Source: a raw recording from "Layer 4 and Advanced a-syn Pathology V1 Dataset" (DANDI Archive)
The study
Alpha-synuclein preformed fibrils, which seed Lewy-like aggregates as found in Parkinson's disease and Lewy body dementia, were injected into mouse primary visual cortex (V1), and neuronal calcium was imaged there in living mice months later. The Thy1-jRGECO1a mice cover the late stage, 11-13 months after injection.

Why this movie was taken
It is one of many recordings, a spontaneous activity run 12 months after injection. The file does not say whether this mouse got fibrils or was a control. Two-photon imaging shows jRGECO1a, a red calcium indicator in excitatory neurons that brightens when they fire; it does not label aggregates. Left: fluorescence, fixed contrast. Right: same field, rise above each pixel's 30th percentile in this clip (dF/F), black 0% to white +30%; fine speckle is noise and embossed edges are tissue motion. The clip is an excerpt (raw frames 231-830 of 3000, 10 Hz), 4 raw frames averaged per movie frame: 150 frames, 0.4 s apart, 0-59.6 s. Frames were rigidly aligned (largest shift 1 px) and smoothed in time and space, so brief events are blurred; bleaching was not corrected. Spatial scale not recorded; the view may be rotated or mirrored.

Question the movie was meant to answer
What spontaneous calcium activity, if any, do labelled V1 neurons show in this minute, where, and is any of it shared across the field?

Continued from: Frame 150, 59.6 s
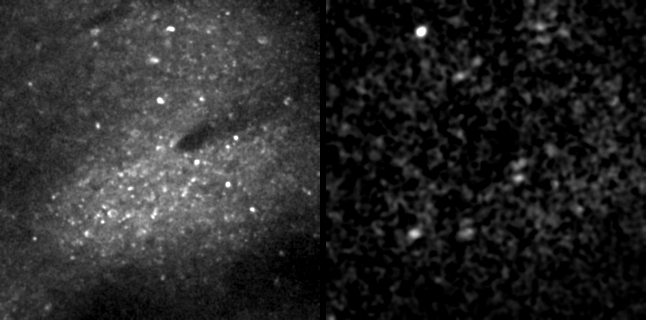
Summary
Excitatory neurons in V1 admit calcium when they fire, and jRGECO1a brightens until pumps and buffers clear it within tenths of a second. With no stimulus programmed, firing would reflect recurrent input, thalamic drive and arousal. Over this minute, a few neurons at a time probably fired brief bursts. A cell below the vessel flashed alone at 2.8-3.6 s. A soma near one upper corner stayed bright against falling neuropil at 16.0 and 27.6 s, and flared at 46.4-47.2 s. A side-margin cell brightened at 34.0-35.2 s and a dense-band cell at 35.6 s. Neighbours below the vessel rose in succession at 51.2-52.0 s, and a cell near the opposite upper corner flared at 48.0, 54.4, 58.0 and 59.6 s.

Diffuse neuropil rose and fell throughout, by about 4-12% of its fluorescence, roughly every 2.5 s to the end of the clip; a 7-8% downward drift, probably bleaching, makes the later cycles look weaker. Steadily bright profiles hardly followed these swings, although they shared the drift. A change of light would have altered both, and a focus shift should have altered the small profiles more, so shared calcium in axons and dendrites is the best explanation.

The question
The movie answers most of it. It supports sparse spontaneous activity in individual neurons below the vessel, in the dense band, at the side margin and near both upper corners. The best evidence is opposite timing to neuropil (27.6 s), isolated brightening (3.2, 35.6 s) and strong dF/F events also visible in fluorescence (46.8, 59.6 s). Sideways tissue motion predicts almost nothing at these cells, but it does account for the embossed edge near a steady bright profile at 12.0 s and about a fifth of the signal below the vessel at 12.4 s.

Field-wide sharing is seen mainly in neuropil, which rises together across the field, though unevenly (at 46.4 s far more in the upper tissue). Elsewhere, V1 neuropil is also much more coherent than neighbouring cells, over at least 200 µm (PMC5519560). Small groups of somata brighten together at 24.8, 29.2, 48.0 and 53.6-54.4 s; the number of cells active at once is within chance, but the upper group recurs together. Nothing here can be attributed to alpha-synuclein.

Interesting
1. Three upper-tissue neurons, one of them the ring-shaped soma, were active together around 48.0, 54.0 and 56.8 s, more often than time-shifted traces predict. Steady profiles showed no matching pattern, so a return to one focal plane is not supported. Confidence is moderate at best, since the cells were picked from one minute of data. Correlating all cells over the full 3000 frames, with volumetric imaging, would test this.

2. The neuropil rhythm, near 0.4 Hz, could follow arousal or slow cortical rhythms, and its coherence depends on brain state elsewhere (PMC5519560). I am confident that it occurs and fairly confident that it is neural, because steady profiles stay level; the same separation appears in another run of this mouse and in a second mouse. A calcium-insensitive reference fluorophore, with pupil, running and local field potential recordings, would settle the source.

3. Many compact bright profiles persist with little response. They are probably lysosomal indicator, which co-localises with LAMP-1 and responds weakly in jRGECO1a neurons (PMC4846379), or lipofuscin; silent, indicator-rich cells remain possible. Emission spectra, unlabelled age-matched mice and LAMP1 staining of the same tissue would distinguish these.

